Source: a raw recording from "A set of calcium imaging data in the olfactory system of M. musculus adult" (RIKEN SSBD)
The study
The authors use two-photon GCaMP imaging in living adult mice, from nose to olfactory bulb, to compare activity during nasal airflow and during odors at several dilutions. This is one recording of many, not chosen for what it shows; it may be uneventful.

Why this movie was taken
It is an acetophenone 1:100 trial with periodic airflow, about one artificial sniff per 0.6 s (both inferred from labels; airflow also from the series' signals). Other trials use guaiacol or continuous airflow. Cells are mitral/tufted cells, inferred to be dendrites in glomeruli. GCaMP variant is not recorded. Both panels show the same 509 x 24 µm strip (0.66 µm per pixel before 3x enlargement). Top: fluorescence in gray. Bottom: dF/F against the 47-52 s mean, blurred 4 µm: black no change, red +30%, yellow +80%, white +150% or more, blue -25%, cyan -50%. Frames are 0.106 s apart, each the mean of 3 scans, covering 47.0-68.8 s of a 76 s recording. Stimulus times are not recorded; odor onset near 54 s is only inferred from sampled trials of the series. No motion or bleaching correction; detector offset not subtracted.

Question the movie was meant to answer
Does calcium signal change along the strip around the inferred odor time, where, in which direction, and does it follow the sniff rhythm?

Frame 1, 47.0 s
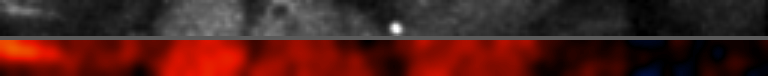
The strip probably crosses several glomeruli of the olfactory bulb, where sensory axons from the nose release glutamate onto the apical dendrites of mitral and tufted cells. Each glomerulus normally gathers input from neurons expressing one odorant receptor, so neighbours can respond differently to the same odor. GCaMP reports calcium entering the dendrites during synaptic drive and spiking. It is an indirect readout, slower than the spikes themselves. Airflow alone can also drive this pathway, because many olfactory sensory neurons are mechanosensitive. The trial therefore asks what acetophenone adds to the artificial sniffs.

Before the inferred odor time, the tissue is already active. Three patches of neuropil, each roughly 60-90 µm wide and probably separate glomeruli, sit about 20-35% above their 47-52 s mean. A thin, dendrite-like process at one end rises further, to around 50%, while the far end stays near its mean or slightly below. This uneven elevation fits a calcium peak driven by airflow, but a decaying earlier response, bleaching or tissue movement could also produce it, and one frame cannot show a rhythm. The compact bright body, about 8 µm across, shows little elevation, so it may be a quiet cell body or autofluorescent material.

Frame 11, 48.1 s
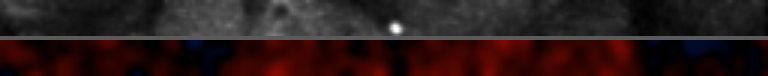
The mitral/tufted dendrites are cycling together before the inferred odor time, probably because each artificial sniff drives a volley of receptor-axon input. Dendritic calcium falls from its raised level to roughly 7-13% below the mean within about 0.3 s, recovers near 47.5 s, dips again by 47.8 s and is modestly raised and still climbing at 48.1 s. This spacing of about 0.5-0.6 s matches the expected airflow rhythm, and the rebounds rule out bleaching or a single decaying response as the main explanation for the first elevation.

The glomeruli share the timing but not the strength: the brightest one peaks highest at 47.0 s and reaches only about 8% at 47.5 s, whereas its neighbour with the dark, round gap reaches about 15% in that cycle. Input or local inhibition may vary between cycles. The compact body and the gap hold position, which argues against large sideways movement, but pulsing in depth could still contribute to such fast drops.

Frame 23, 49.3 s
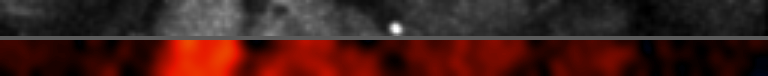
The mitral/tufted dendrites complete two more cycles before the inferred odor time, with high points at 48.2, 48.7 and 49.3 s and low points at 48.5 and 49.1 s. This 0.6 s spacing fits input paced by the artificial sniffs, and in a trial of the same strip under continuous airflow the 0.6 s rhythm is almost absent, so the sniffs rather than heartbeat or breathing probably set it. Calcium rises from trough to peak within about 0.2 s and falls about as fast once it begins to drop, as expected if a brief, synchronous burst of receptor-axon input opens calcium channels and clearance then takes over.

The brightest glomerulus gains most: its three peaks reach roughly 14%, 22% and 35% above its mean, while its neighbours stay near 10-18%. The strong signal stops near this glomerulus's borders, favouring local differences in input or inhibition over a uniform brightness change. Three peaks do not establish a trend. The compact body again barely changes, which limits how much depth pulsation can contribute.

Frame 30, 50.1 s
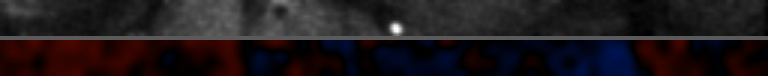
The mitral/tufted dendrites pass through one more airflow-paced cycle before the inferred odor time, but more weakly. Calcium falls from its 49.3 s peak to at or below the mean by 49.5 s, reaches its trough at 49.6-49.8 s and rebounds at 49.9-50.0 s, keeping the 0.6-0.7 s spacing. The brightest glomerulus reaches only about 15%, against 35% before, so its earlier growth was cycle-to-cycle variation rather than a trend.

The glomeruli differ only slightly in timing. The gap-bearing glomerulus is already about 9% below its mean at 49.5 s, when the brightest is near its own, and by 49.8 s it is partly recovered while the brightest is still 12% below; yet both are low at 49.6 s and peak together at 49.9-50.0 s. Unequal receptor input or local inhibition could shape each one's waveform without shifting the whole cycle.

Most of the drop takes about 0.2 s. That is fast for many GCaMPs, so pulsing in depth may contribute, although the compact body stays steady.

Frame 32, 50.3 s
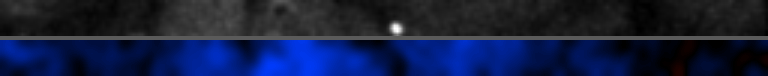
The mitral/tufted dendrites enter the quiet phase between airflow-driven volleys, still before the inferred odor time. With little new receptor-axon input, calcium entry probably drops and clearance takes over. The fall spreads over about 0.2 s, and the low point at 50.3 s comes about 0.6 s after the previous one, so the rhythm holds.

The gap-bearing glomerulus falls furthest, from near its mean to about 20% below, as deep as its earlier troughs. The brightest glomerulus falls in step, from about 3% above its mean to about 15% below, so the two share the quiet phase and differ mainly in depth. Local inhibition could deepen the trough, but the baseline mean includes the peaks, so a value below it need not mean active suppression. The far end stays near its mean and the compact body is steady, arguing against a uniform brightness change; local depth pulsation remains possible.

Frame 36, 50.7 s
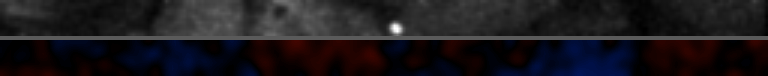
The mitral/tufted dendrites receive another volley, probably airflow-driven, before the inferred odor time, and glomeruli take it up unequally. In the gap-bearing glomerulus, calcium climbs from its deep trough to near the mean within 0.1 s, reaches about 15% above it at 50.5-50.6 s, and is only slightly raised at 50.7 s. That peak comes about 0.6 s after the last.

The brightest glomerulus stays low at 50.4 s, barely reaches its mean at 50.5-50.6 s, then dips slightly below at 50.7 s while its neighbour is still raised. Its small rise comes at the same time as its neighbour's peak, so it probably received weaker input or stronger inhibition this cycle rather than a delayed volley.

The wide patch beyond the compact body also splits: its far part is raised by 50.4 s and falls by 50.6 s, while its near part stays high. It may contain two glomeruli. These staggered phases argue against a uniform brightness change, though local depth pulsation could still contribute.

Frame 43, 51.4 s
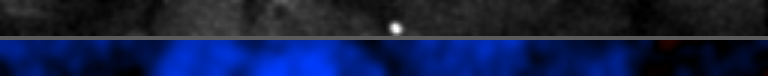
The mitral/tufted dendrites go through one more probably airflow-driven volley before the inferred odor time, then drop into a deep trough. Calcium is low across nearly all glomeruli at 50.8-50.9 s. In the gap-bearing glomerulus it then jumps from about 10% below its mean to 18% above by 51.0 s and 25% by 51.1 s, some 0.6 s after its last peak. By 51.4 s it is about 20% below, matching its deepest earlier trough.

The response is unequal. The brightest glomerulus reaches only about 5% above its mean at 51.1 s, at the same time as its neighbour's peak, so this is a second weak cycle rather than a delayed one; unequal input or inhibition could cause it. The thin process at the near end peaks slightly later, at 51.2 s and about 18%.

Both parts of the wide patch are raised at 51.0 s and peak near 13-15% at 51.1 s, so this cycle neither needs nor excludes two glomeruli there. A 28-point rise within 0.1 s is steep for many GCaMPs, so depth pulsation may contribute, although the compact body stays steady.

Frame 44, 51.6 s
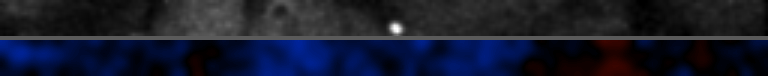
The mitral/tufted dendrites begin to recover from the deep trough, still before the inferred odor time, as the next volley of receptor-axon input, probably airflow-driven, arrives. The timing fits: this rise starts about 0.5 s after the gap-bearing glomerulus's last peak at 51.1 s.

Recovery is uneven. Calcium in the brightest glomerulus returns from roughly 20% below its mean to near it within 0.1 s, while its gap-bearing neighbour is still about 10% below. In the two preceding cycles the gap-bearing one rose first and further, so neither glomerulus consistently leads; the balance of input and local inhibition probably varies from sniff to sniff.

In the wide patch, the far part is already slightly above its mean while the part near the compact body remains about 8% low. A similar split appeared at 50.4 s, making two glomeruli plausible. The compact body holds steady, so slight depth movement can contribute only a little.

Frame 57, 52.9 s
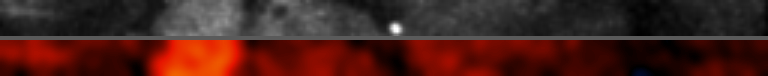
The mitral/tufted dendrites complete three more cycles, probably airflow-driven, with high points at 51.8, 52.3 and 52.9 s, but the brightest glomerulus takes part unevenly. It rises about 20% at 51.8 s and manages only about 7% at 52.4 s, while its gap-bearing neighbour reaches about 15%. It then jumps from a 10-15% deficit to about 40% above its mean within 0.2 s, its largest peak so far. Its neighbours rise only about 15%. A nearly skipped volley may have let its receptor-axon terminals recover from depression or released it from local inhibition. Irregular activity of its own is another possibility: under continuous airflow this glomerulus also fluctuates more than its neighbours.

This precedes the inferred odor time and only slightly exceeds the 35% reached at 49.3 s, so one peak is not evidence of odor. The rise follows the glomerulus's borders and the compact body stays steady, favouring local calcium entry, with depth pulsation still possible.

In the wide patch, the far part is raised first at 51.6 s and is lower than the near part at 52.5 s, supporting two glomeruli.

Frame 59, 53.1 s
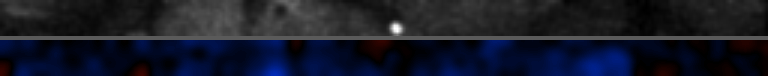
The mitral/tufted dendrites leave the volley and enter the quiet phase before the inferred odor time, probably because receptor-axon input pauses between artificial sniffs. The brightest glomerulus loses its large peak first: calcium drops from about 40% to 15% above its mean within 0.1 s, while the gap-bearing neighbour and the near part of the wide patch ease only from about 15% to 10%. By 53.1 s all three are slightly below their means, so the big response was a brief transient that left no sustained elevation.

The far part of the wide patch is already near or slightly below its mean at 53.0 s, and reaches about 10% below at 53.1 s. It again runs ahead of the near part, strengthening the case for two glomeruli.

Losing more than half the peak within 0.1 s is fast for many GCaMPs, so depth pulsation may exaggerate it. The steady compact body and staggered falls argue against a uniform brightness change, but cannot exclude local movement.

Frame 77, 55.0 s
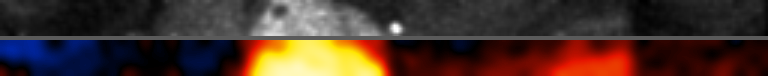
The mitral/tufted dendrites of two glomeruli now give what is probably the first acetophenone response, about 1 s after the inferred odor time. The sniff-paced cycle continues first, with high points near 53.5, 54.1 and 54.7 s and low points between. The gap-bearing glomerulus reaches about 23% at 54.1 s, an ordinary peak, and after 54.7 s it falls as usual, to just below its mean at 54.9 s. Within the next 0.1 s it leaps to about 100-115% above the mean, up to its borders, just when the rhythm predicts a trough and about 0.2 s before the next airflow peak is due. Odorant binding and the receptor cascade probably deliver a strong volley of glutamate off the usual airflow beat.

The far part of the wide patch rises to about 30% while its near part stays close to 5%, supporting two glomeruli. The brightest glomerulus is near or slightly below its mean, fitting its usual trough, so inhibition is not needed to explain it. The gap and compact body hold still, making movement an unlikely cause. One peak cannot yet show whether the response lasts.

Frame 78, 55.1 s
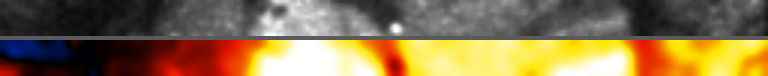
The mitral/tufted dendrites of several more glomeruli now join the probable acetophenone response. In the near part of the wide patch, calcium jumps from about 5% to 100-115% above its mean within 0.1 s, while the far part climbs from 30% to about 120-140%. The gap-bearing glomerulus also reaches the top of the scale in places, so its true peak is unknown. It led, the far part followed and the near part came last; receptors more sensitive to the odor probably drive their glomeruli to threshold sooner.

The far end, often quiet during airflow cycles, reaches roughly 40-100%, which suggests odor recruits inputs that airflow barely engages. The glomerulus I called brightest, now outshone, begins to rise across its whole width, by about 20% and up to 35% at the side facing the gap-bearing one. Spillover light may add to that edge but hardly to the rest, because the glomerulus did not rise at 55.0 s when its neighbour was already above 100%. The near end stays slightly low. This selectivity and the steady compact body argue against movement, though the jump is steep for GCaMP.

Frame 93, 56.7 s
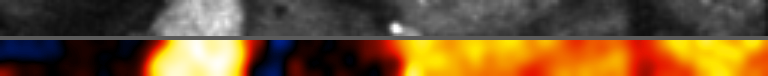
The mitral/tufted dendrites now split into different response modes under probable acetophenone drive, all still paced by the sniffs. The brightest glomerulus joins late: by 55.5 s calcium reaches over 130% above its mean up to its borders, then swings between about 75-80% and 130-140%. Its peaks at 55.5, 56.1 and 56.7 s come about 0.2 s after those of the wide patch, so its input probably arrives with a longer latency.

The gap-bearing glomerulus, which led, weakens step by step. It holds near the top of the scale until 55.4 s, peaks again near 125% at 55.7 s, dips to about 45% at 56.1 s, recovers only to 80% at 56.3 s and is back at its mean in the trough at 56.7 s. Its sensitive receptor axons may adapt or enter depolarization block; presynaptic or lateral inhibition could also contribute.

The wide patch and far end keep the rhythm at near-constant strength, peaking at 55.3, 55.9 and 56.5 s with troughs near 50-65%, so odor boosts each volley there. A small elongated structure beside the compact body also brightens, probably a cell body or process. The near end barely changes and its airflow cycles shrink. These opposing trends make movement an unlikely cause.

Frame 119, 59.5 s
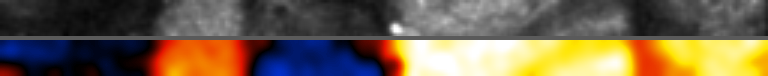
The mitral/tufted dendrites of the gap-bearing glomerulus go from failing excitation to probable suppression, one sniff at a time. It still answers every sniff, but its calcium peaks shrink from about 45% above the mean at 57.0 s to 18% at 57.6 s, 13% at 58.1 s, 6% at 58.7 s and none by 59.4 s, while its troughs deepen to about 25% below at 59.2 s, lower than before the odor. Input that fades with each inhalation fits adapting receptor axons: in other mice, falling mitral/tufted calcium is nearly always matched by falling glutamate release, giving little evidence for lateral inhibition [PMC8059884]. Inhibition or after-hyperpolarization could still add to it here.

The wide patch and far end remain excited and modulated, with peaks every 0.6 s through 59.5 s. The wide patch holds near 140-150% at its peaks, the far end nearer 100-120%, so odor is still present. The brightest glomerulus keeps peaking about 0.2 s later, at 120-135%, often when the wide patch is falling. Its troughs deepen from about 85% to 50%, so its calcium clears further between volleys while each volley stays strong.

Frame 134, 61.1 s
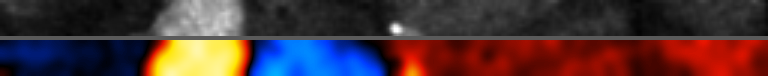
The mitral/tufted dendrites keep following the sniff rhythm, but the glomeruli now peak at different moments within each sniff. The brightest one swings between about 45-60% and 120-125% above its mean, high at 59.7, 60.3 and 61.0 s, over 0.2 s after the wide patch and nearly out of phase with it. A longer response latency or alternating lateral inhibition could set this offset. The gap-bearing glomerulus instead crests about 0.1 s before the wide patch. The brightest one's peaks have not weakened since 59.2 s, so its response is not fading.

The gap-bearing glomerulus is suppressed but not silent. Its calcium still rises to within 5% of its mean at 59.9 and 60.5 s, then drops to about 30% below at 61.1 s, its deepest trough. Some rhythmic input probably persists, so complete block of its receptor axons is unlikely at this stage.

The wide patch still reaches about 135% at its 60.1 and 60.7 s peaks. By 61.1 s it and the far end fall to about 15-20%, their lowest in recent cycles; the next peak must show whether odor drive is ending. The compact body remains steady.

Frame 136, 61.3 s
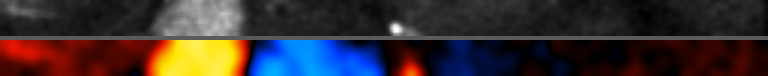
The mitral/tufted dendrites of the wide patch and far end lose most of their remaining calcium elevation, as odor drive there probably weakens or pauses. The wide patch falls from about 16% above its mean to 5% within 0.1 s, and by 61.3 s its near part is slightly below the mean; the far end keeps roughly 5%. Earlier troughs under odor stayed near 35-40%, and a new peak is now due but has not begun, so odor drive may be ending.

The near end moves the opposite way, from about 5-10% below its mean to 15-25% above, led by the thin process. Its airflow cycles were damped during the odor, so an airflow volley probably reaches it again as inhibition from its excited neighbours lifts.

The brightest glomerulus declines only slightly, to about 90%, so its drive or calcium clearance outlasts the wide patch's. The gap-bearing glomerulus shows no rebound and stays 30-35% below its mean, consistent with continuing suppression. The small structure beside the compact body, visible since about 56.5 s, remains raised and fades slowly; it is probably a cell body or process, not a shift of the compact body, which stays in place.

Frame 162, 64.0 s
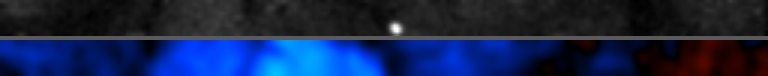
The mitral/tufted dendrites lose their acetophenone excitation, probably because odor has ended. The brightest glomerulus keeps about 80-85% until 61.5 s, with a last small bump there, then falls to 35% at 61.7 s, near its mean at 62.2 s, and 25% below by 64.0 s. The quick drop after that bump suggests one weak late volley, followed by calcium clearance and GCaMP decay. The wide patch misses its expected peak and settles slightly low, while the far end returns to 0-5%.

The gap-bearing glomerulus stays about 35% below its mean and shows no cycles at all. Because its neighbours are no longer strongly active, their ongoing lateral inhibition is a weaker explanation; adapted or blocked receptor axons, after-hyperpolarization or lingering presynaptic inhibition fit better. After prolonged odor in other mice, weakened glomerular responses were traced to adaptation in the nose, not to failing axon terminals [PMC4585128].

The near end still cycles about every 0.6 s, peaking near 61.4, 61.9, 62.5, 63.1 and 63.7 s, so artificial airflow continues. The wide patch hardly follows it, which suggests its airflow response is depressed too. The structure beside the steady compact body fades slowly over about 2 s.

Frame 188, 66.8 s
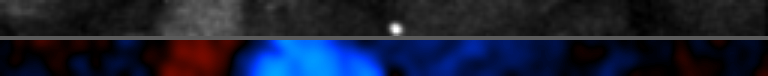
The mitral/tufted dendrites of the brightest glomerulus regain airflow-driven activity after the probable odor, while those of the gap-bearing glomerulus stay suppressed. In the brightest one, successive peaks climb from about 17% below its mean at 64.2 s to 7% below at 65.5 s, then 4% and 12% above it at 66.0 and 66.7 s, with troughs near 20-25% below between them. The near end peaks with it or within about 0.1 s, roughly every 0.6 s, so the artificial sniffs are still driving receptor axons and the brightest glomerulus is recovering its sensitivity sniff by sniff.

The gap-bearing glomerulus holds about 35% below its mean with no cycles, over 5 s after its last small response and with its neighbours quiet. Adapted or blocked receptor axons that no longer pass on airflow input best fit this, though long after-hyperpolarization or presynaptic inhibition remains possible. The wide patch stays slightly low with faint cycles and the far end near its mean. The steady compact body argues against movement as the cause of this contrast.

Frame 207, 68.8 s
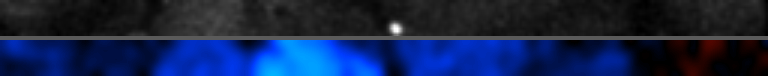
The mitral/tufted dendrites outside the gap-bearing glomerulus are again following probable airflow volleys, each glomerulus with its own strength. The near end peaks at 67.3, 68.0 and 68.5 s, one sniff apart. The brightest glomerulus peaks with it but unequally, from 4% below its mean at 67.3 s to 13% above at 68.0 s and 7% at 68.5 s, and is near 20% below by 68.8 s. It therefore answers each sniff, with the same cycle-to-cycle variation it showed before odor.

The wide patch's near part also cycles, from about 15% below its mean to between its mean and 6% below, so its airflow response is returning but remains reduced. The gap-bearing glomerulus stays about 35% below with almost no modulation, about 8 s after its last visible response. Restored cycling next door makes loss of airflow an unlikely cause and favours a local one, such as adapted or blocked receptor axons. The far end remains near its mean, arguing against uniform bleaching. Recovery is not seen before the movie ends.

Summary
Receptor axons from the nose excite mitral/tufted dendrites in glomeruli, and GCaMP reports the resulting calcium. From 47 to 54.7 s, several probable glomeruli cycled every 0.6 s, fitting artificial sniffs that drive mechanosensitive receptor neurons; a continuous-airflow trial of the same strip nearly lacks this rhythm. Peaks were mostly 10-40% above the mean, and their strength varied between glomeruli and cycles.

At 55.0 s, calcium in the gap-bearing glomerulus passed 100%, probably the first acetophenone response. The wide patch and far end followed at 55.1 s, and the brightest glomerulus by 55.5 s. These later responders peaked on every sniff until about 61 s, the brightest about 0.2 s after the wide patch.

The gap-bearing glomerulus also kept cycling, but its peaks shrank with each sniff, from the top of the scale to none by 59.4 s. After 61.1 s the other glomeruli lost their excitation, probably because odor ended, and airflow cycles continued or returned outside it. It stayed about 35% below its mean, without cycles, through 68.8 s; adapted or blocked axons, after-hyperpolarization or inhibition could explain this.

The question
Calcium clearly changes after the inferred odor time: it rises in the gap-bearing glomerulus (55.0 s), wide patch and far end (55.1 s) and brightest glomerulus (by 55.5 s), while the near end changes little except that its airflow cycles shrink. The gap-bearing glomerulus then reverses direction gradually (55.7-61.1 s) and is still low at 68.8 s.

Activity follows a 0.6 s rhythm before odor, during odor in every responding glomerulus, and afterwards in the near end, brightest glomerulus and, weakly, the wide patch. Only the gap-bearing glomerulus loses it, after 60.5 s. A second acetophenone trial repeats the response order, the stepwise decline and the long silence. Without recorded odor and airflow times or a no-odor control, exact stimulus locking is not proved.

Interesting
1. The earliest responder becomes the suppressed one. Its receptor axons may be the most sensitive and fail by adaptation or depolarization block; work on glutamate release onto mitral/tufted cells favours falling input over lateral inhibition [PMC8059884]. I am confident in the sequence, which repeats, but not the mechanism. Under continuous airflow the same glomerulus also dropped after acetophenone but was back near its baseline by about 68 s, so pulsed airflow, or the different baseline it sets, may matter. Lower odor doses, axonal calcium or glutamate imaging would test this.

2. Neighbouring glomeruli peak at different moments within a sniff during odor: the gap-bearing one about 0.1 s before the wide patch and the brightest about 0.2 s after it, although before odor they peak together. Different response latencies or alternating inhibition could separate their outputs. I am confident of the offset, which repeats in two other acetophenone trials. Recording airflow and blocking GABA receptors could distinguish these causes.

3. Airflow responses vary from cycle to cycle: the brightest glomerulus barely responds at 50.6 and 52.4 s, then reaches 40% at 52.9 s. Synaptic depression and recovery, or irregular activity of its own, could produce this. Confidence in the cause is low, although the steady compact body makes depth pulsation a small part. Varying sniff intervals while imaging glutamate would test it.

